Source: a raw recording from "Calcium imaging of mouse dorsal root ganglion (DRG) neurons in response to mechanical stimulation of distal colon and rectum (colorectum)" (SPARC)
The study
The authors remove the mouse colorectum with its spinal nerves and T12 to S1 DRGs, keep them connected in warm Krebs solution, and image the ganglia while the colorectum is distended, sheared by fluid flow or given chemicals. The aim is to characterise colorectal afferents and map where they lie in the ganglia.

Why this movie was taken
It is one of many recordings made to survey responses across ganglia and stimuli. It shows the S1 DRG of a male mouse, 25.8 weeks, zymosan group. The file name indicates mucosal shear; "Lyr2" probably means a second focal layer (unsure). VGLUT2 sensory neurons express GCaMP6f (brighter when calcium rises). Widefield. Top: fluorescence as deposited, reduced in size. Bottom: the same field, aligned, showing local rise over baseline relative to surroundings (black none, white 4%), lightly smoothed. It hides field-wide changes; movement, focus shifts or debris can light it up, and rings or crescents are probably dust. One frame in 11 of 1904 was kept, so brief events can be missed. Stimulus onset, frame times and scale are not recorded; complete recordings of the series last about 30 to 35 s. Only a small share of a ganglion's neurons serve the colon.

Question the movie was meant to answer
Do any neurons in this ganglion change their calcium signal during mucosal shear, and if so where and when?

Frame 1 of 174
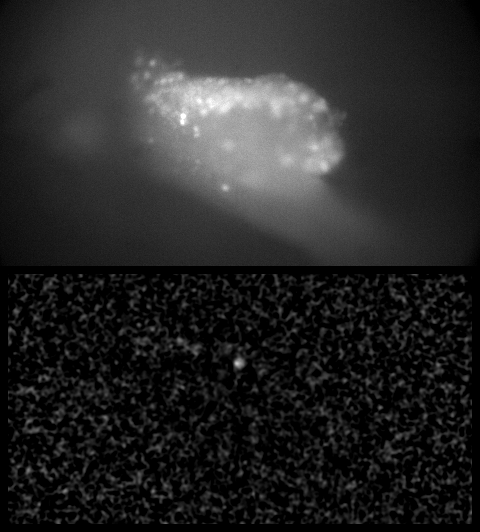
This is an S1 dorsal root ganglion, still wired to the colorectum. Its pseudounipolar sensory neurons each send one branch to the periphery and one toward the spinal cord, and S1 colorectal afferents normally travel in the pelvic nerve. When shear deforms mucosal endings, mechanically gated channels should depolarise them. Spikes that invade the soma open voltage-gated calcium channels, and GCaMP6f brightens, so a soma flash reports firing that began far away in the gut wall. The experiment asks which few somata do this. Zymosan is used in other work to sensitise colorectal afferents, but one recording cannot show that.

VGLUT2 neuron somata crowd along one margin and one end of the ganglion, while the paler, blurred tissue running out of it is probably axon bundles of the root or nerve. The steady brightness of certain somata may reflect GCaMP6f expression, resting calcium or depth, so it does not identify responders.

Most of the ganglion is near baseline, but one compact, soma-sized spot within the crowded margin is already elevated. This is probably a neuron with raised calcium, either spontaneously active or already driven. With stimulus onset unknown, shear cannot be credited yet, and only its later time course can argue against a focus shift.

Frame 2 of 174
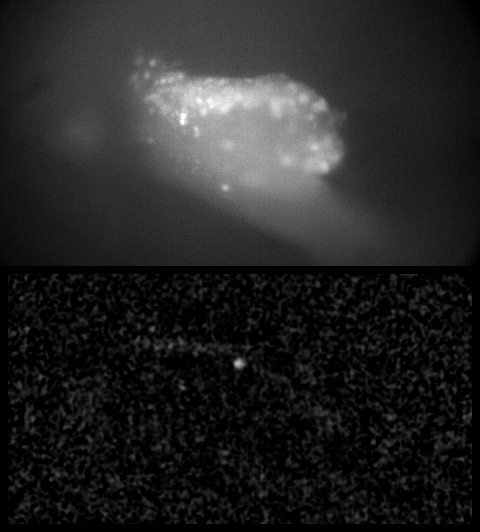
The same neuron in the crowded margin still holds raised calcium, with a compact signal of about the same size and strength as before. Its persistence makes random noise unlikely. If this recording has the usual length, only about 0.2 s has passed. Calcium in a sensory soma is generally cleared more slowly than that, by pumps, exchangers and mitochondrial uptake, so continued firing and the tail of an earlier burst would look alike here. Either way, the cell did not begin its response in this interval, and shear still cannot be credited.

No other neuron has convincingly joined it. A faint band now follows the ganglion's outer edge, and a weak spot lies at the brightest pair of cells. Both are places where a slight tissue shift would mimic a calcium rise, so they are probably movement rather than a row of afferents firing together. The elevated neuron lies inside that edge and has stayed steady while the band changed, which modestly favours real calcium in that cell.

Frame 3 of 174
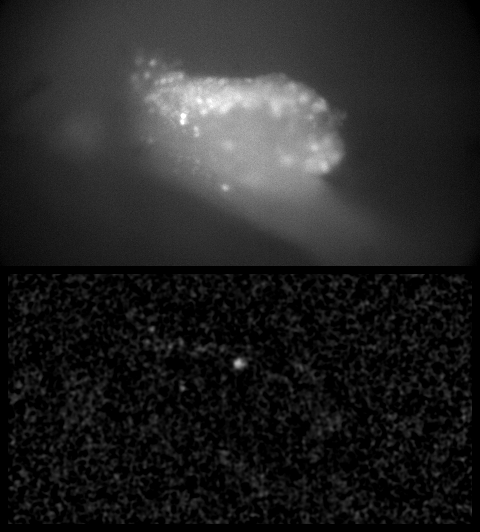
The same margin neuron is still the only one with convincingly raised calcium, and its signal is about as strong and compact as before. Over three sampled frames, probably about 0.4 s, it has neither clearly climbed nor decayed. A soma near the plateau of a response, with entry through voltage-gated channels roughly matching clearance, would look like this, but so would the early part of a slow decay. Without a visible onset, shear still cannot be credited.

The faint band along the ganglion's edge has weakened and broken up while this neuron held steady, which supports treating the two separately: the band is probably slight tissue movement. Weak spots persist at the brightest pair of cells and at one of the scattered cells beyond the crowded end. Both sit on bright, sharp-edged somata, where a small shift would give the same signal, so neither counts as a recruited afferent yet.

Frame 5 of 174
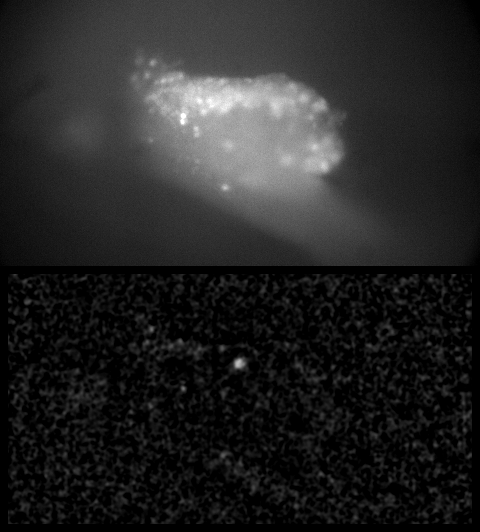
The margin neuron still holds its calcium up, and the rest of the ganglion stays close to baseline. Its signal is compact, steady and at most marginally stronger than before, a difference too small to call renewed firing. The plateau has now probably lasted about 0.7 s. In other neurons GCaMP6f itself dims within a few hundred milliseconds once calcium falls, so slow indicator unbinding alone is unlikely to explain it. Soma calcium is probably still raised, either by continued spiking or by slow clearance after a larger burst.

No second neuron has joined. The weak spots at the brightest pair and the scattered cell beyond the crowded end persist without growing. A faint trace lies at the isolated bright cell beside the axon bundle and along the bundle's edge, again where a slight tissue shift would mimic activity. With no visible onset, the active neuron could be spontaneously firing or shear-driven.

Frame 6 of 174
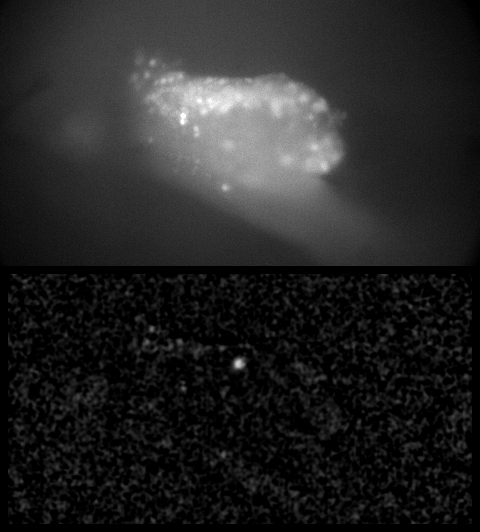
The margin neuron is still holding its calcium up, about 1 s into the recording if the length is typical, with no clear climb or decay since the last note. Its signal looks very slightly fuller, but that is within the flicker between frames and does not show a new burst. Ongoing spiking that keeps pace with clearance, or a slow decay from a large earlier load, both remain possible.

No other neuron has started a response. The somata at the ganglion's far end, near the axon bundle, show only a very faint, diffuse haze with no cell-sized peak, more like scattered light or a slight focus change than afferents firing together. The weak spots at the brightest pair persist almost unchanged. Besides movement, gradual bleaching of very bright cells could leave them slightly above baseline early on. The margin neuron is itself one of the brighter somata, but several brighter neighbours in the same margin show no comparable signal. Bleaching shared by all bright cells therefore explains it poorly, though faster bleaching in this one cell cannot be excluded.

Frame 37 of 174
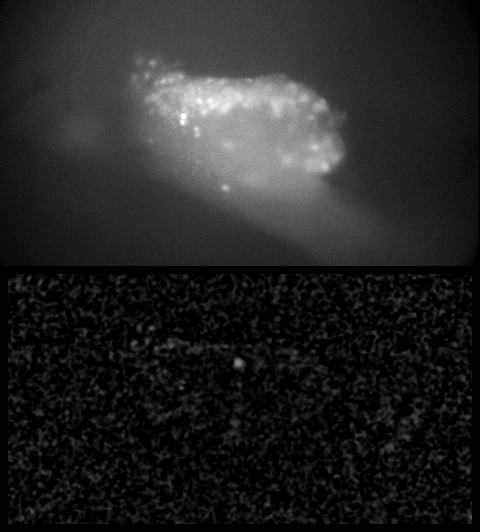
The margin neuron is losing signal very slowly, while the ganglion around it has begun to tremble. About 7 s into a recording of typical length, the cell is roughly 0.5 to 1% dimmer relative to its surroundings than at the start, but still stands out. What looked like a plateau was probably the start of a slow decline.

The tissue lay almost still until about frame 25 (5 s), then started to jitter from frame to frame and has kept jittering, with one larger jolt near frames 31 and 32. My guess is that flow through the colorectum was switched on here and shook the attached ganglion, although no stimulus record confirms it. If so, this neuron was bright and already fading before shear began, and the motion brings no calcium rise in it. That argues against shear as the cause of its elevation.

In mouse DRG somata GCaMP6f usually returns to baseline within 1 to 2 s of firing (PMC6513768). Slowly tapering firing or slow calcium release from mitochondria could sustain the signal for longer, but so could bleaching peculiar to this cell. No second neuron has joined: the traces at the brightest pair, scattered cells and edge strengthen as the tissue moves.

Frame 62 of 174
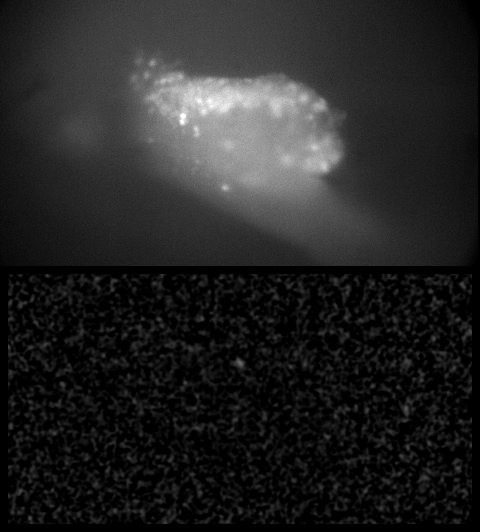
The margin neuron has lost more of its signal, about 11 s into a recording of typical length. Its soma is now only modestly above the recording's baseline and clearly dimmer than in the last note, a decline over seconds with no step or fresh rise. Clearance by pumps, exchangers and mitochondria may be outpacing entry as firing slows, but bleaching in this cell would look the same. A focus shift is less likely, because the neurons packed around it are not fading with it.

The ganglion keeps trembling, as it would if flow were still running through the attached colorectum, though that is a guess. The edge lit up as a thin line around frame 59 and faded within a few sampled frames, one of the larger jolts, while this neuron barely changed. The scattered cells beyond the crowded end and the brightest pair flicker repeatedly with the motion. Calcium would not be expected to rise and fall in step across sharp-edged structures like this, so these are not firing afferents.

No second afferent has been recruited. The single signal is fading at a pace that the tissue motion does not alter.

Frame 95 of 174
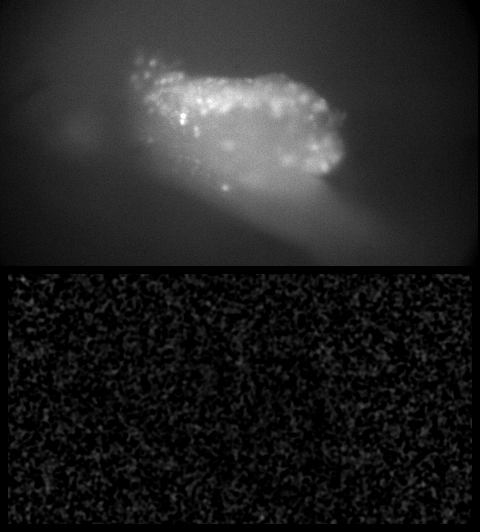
The margin neuron is still fading and has now come close to the recording's own baseline, roughly 18 s into a recording of typical length. Only a weak trace of its signal is left in the surrounding flicker. Its fluorescence relative to neighbouring tissue is about 2.5% lower than at the start and has fallen at a nearly constant rate. That baseline is only a reference level for this recording, so nearing it does not mean the cell has reached resting calcium, and the fall shows no sign of levelling off.

Calcium cleared by pumps and exchangers after firing stops would normally fall fast and then flatten. An almost straight decline over many seconds fits that poorly. It fits better with very gradually tapering activity, slow recovery from a large calcium load, or faster bleaching in this cell than in its neighbours.

The ganglion's upper edge lit as a thin line near frame 93 and disappeared within a couple of sampled frames without any soma responding, part of the continuing tissue jitter. No other neuron holds a cell-sized signal. If that jitter means flow is on, shear is driving no sustained response detectable in this focal layer, though brief or deeper responses could be missed.

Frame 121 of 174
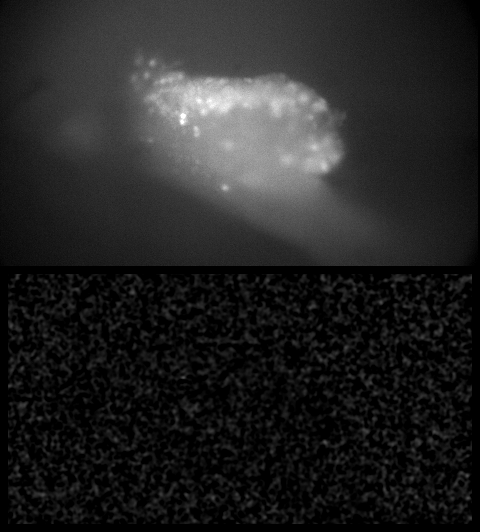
The margin neuron has now dropped to the recording's baseline and is passing through it, about 23 s into a recording of typical length. Its fluorescence relative to the surrounding tissue is still falling at about the same pace as before, so the cell has not settled at rest. No pause, plateau or renewed burst interrupts the fall. A process that has run so evenly from the first frame is unlikely to be an afferent switching on and off with a stimulus. Slow calcium recovery or faster bleaching in this one cell remain possible.

No other neuron holds a cell-sized calcium rise. A faint line along the upper edge and a thin sliver at the brightest pair, with a dark gap beside it, appear only momentarily. They fit the small tissue shifts that continue through this stretch, not calcium entry in those cells.

Silent somata do not prove silent endings. Shear may miss the receptive fields of the neurons in view, or evoke too few spikes to survive the sparse sampling. In earlier work only about 8% of recorded lumbosacral colorectal afferents lay in S1, and about a fifth of those were the mucosal type that responds to shear but not distension (PMC6513768), so few responders are expected here.

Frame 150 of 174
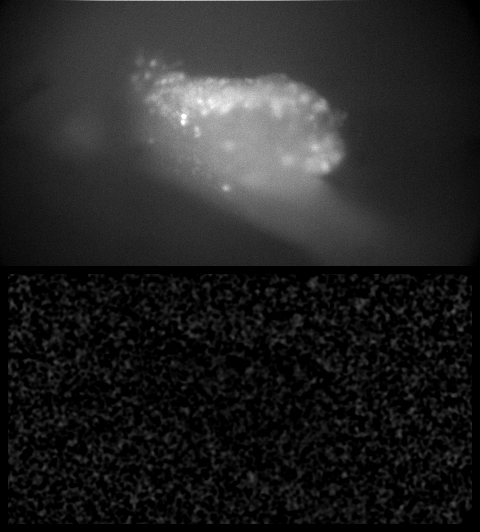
The margin neuron keeps dimming below the recording's baseline: about 28 s into a recording of typical length, its soma is darker relative to its surroundings than it was in the last note. This is a continuing loss of signal in one cell, not a neuron resting after a response. Calcium that was high before imaging could still be draining away, or the indicator in this cell could be bleaching faster than in its neighbours. The fluorescence of one indicator cannot separate the two.

No other VGLUT2 neuron shows a calcium rise above the flicker. A faint line along the upper edge came and went near frame 141 without any soma brightening, as expected of a small tissue shift. The ganglion is still trembling and shifts a little further at the end of this stretch. If the trembling does mark flow through the gut, about 20 s of shear has recruited no neuron that stands out in this layer. A brief burst between the kept frames, or an afferent lying out of focus, could still have been missed.

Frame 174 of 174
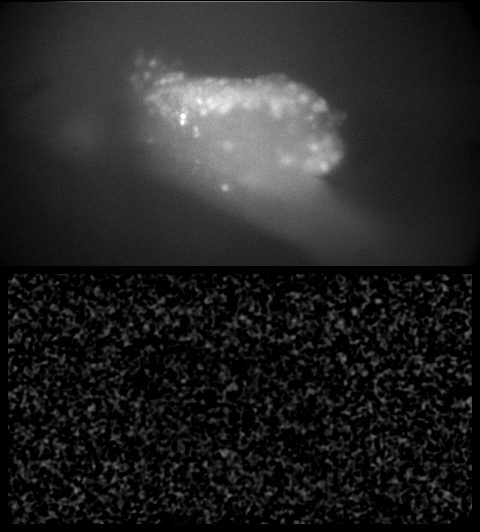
The ganglion comes to rest while the margin neuron goes on fading. The tissue makes a last, larger shift around frames 150 to 158 and then lies nearly still, as it did in the first 5 s, so the flow that probably shook it may have stopped. The neuron's decline does not change when the motion stops. By the end the soma is about 4 to 5% dimmer relative to its surroundings than at the start.

No other VGLUT2 soma holds a convincing calcium rise, so there is no sign of an offset response. A weak patch appears in the paler tissue just inside the crowded margin as the ganglion shifts, and it lingers for the last two to three seconds. It is curved around a dark gap and does not sit on a distinct soma, so dust revealed by the shift explains it better than a deep neuron starting to fire. The stronger flicker at the very end extends beyond the tissue and is imaging noise.

This focal layer therefore offers one changing cell, whose steady fall spans the periods before, during and after the tissue motion. Slow calcium recovery is possible, as is bleaching in that cell. A shear-driven response would be expected to change pace with the stimulus, and this signal did not.

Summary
In this S1 ganglion, the somata of VGLUT2 sensory neurons sit far from their endings. Shear of the gut mucosa can appear here only if spikes reach a soma, open voltage-gated calcium channels and brighten GCaMP6f. One neuron in the crowded margin was brightest at the start and faded almost linearly through the whole recording, losing about 4 to 5% relative to its surroundings. It stood out strongly through frame 6 (about 1 s, if the recording has the usual length), was dimmer by frame 37 (7 s), crossed the recording's own baseline by about frame 120 (22 s) and kept falling to the end. It never settled.

The ganglion itself was nearly still until about frame 25 (5 s), trembled until about frame 158 (29 s), then lay still again. Flow through the attached colorectum probably shook it, which would make this the shear period, but no stimulus record confirms that. The neuron was already fading before the trembling and did not change pace when it started or stopped. The edge lines and the flickering at bright, sharp-edged cells followed the motion. No other soma held a convincing rise.

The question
Partly. One neuron in the crowded margin changed its signal, but as a slow, steady fall from frame 1 to frame 174, and nothing ties it to shear: it has no onset, and it ran unchanged through the probable shear period. A soma at the same place fades in the same way in the distension recording of this focal layer, so the fall does not depend on shear. I saw no other neuron recruited in this layer. Sustained rises of several percent should have been visible, but rises of 3% or less, events between kept frames and deeper cells could be missed. Few responders are expected in S1, which held about 8% of lumbosacral colorectal afferents in earlier work, about a fifth of them mucosal (PMC6513768). The movie therefore does not show that the ganglion lacks shear-sensitive afferents.

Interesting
First, the margin neuron fades over the whole half minute, whereas GCaMP6f in DRG somata usually returns to baseline within 1 to 2 s (PMC6513768). Movement and focus explain it poorly, because the cells around it lost only about 2 to 4% of their raw fluorescence while it lost about 8%. Recovery from a large calcium load, perhaps with slow mitochondrial release, or unusually fast bleaching of this cell are both possible. Confidence in either is low. Pausing the light between short exposures would separate them, since bleaching stops in the dark and calcium recovery does not.

Second, the brightest somata stay bright. They could have high expression, high resting calcium from injury, or autofluorescent lipofuscin. The brightest pair is clipped in the fluorescence panel, so its steadiness cannot be judged there; the other bright cells faded only as much as the tissue around them. Imaging at other wavelengths, a viability dye and high potassium at the end would help.

Third, most visible neurons stay quiet despite the zymosan group. Sensitisation, if present, need not produce widespread spontaneous firing; it may only lower thresholds in a few afferents. This is a guess from one recording. Graded shear in matched zymosan and control ganglia, with synchronised timing and electrical nerve stimulation to confirm responsiveness, would test it.

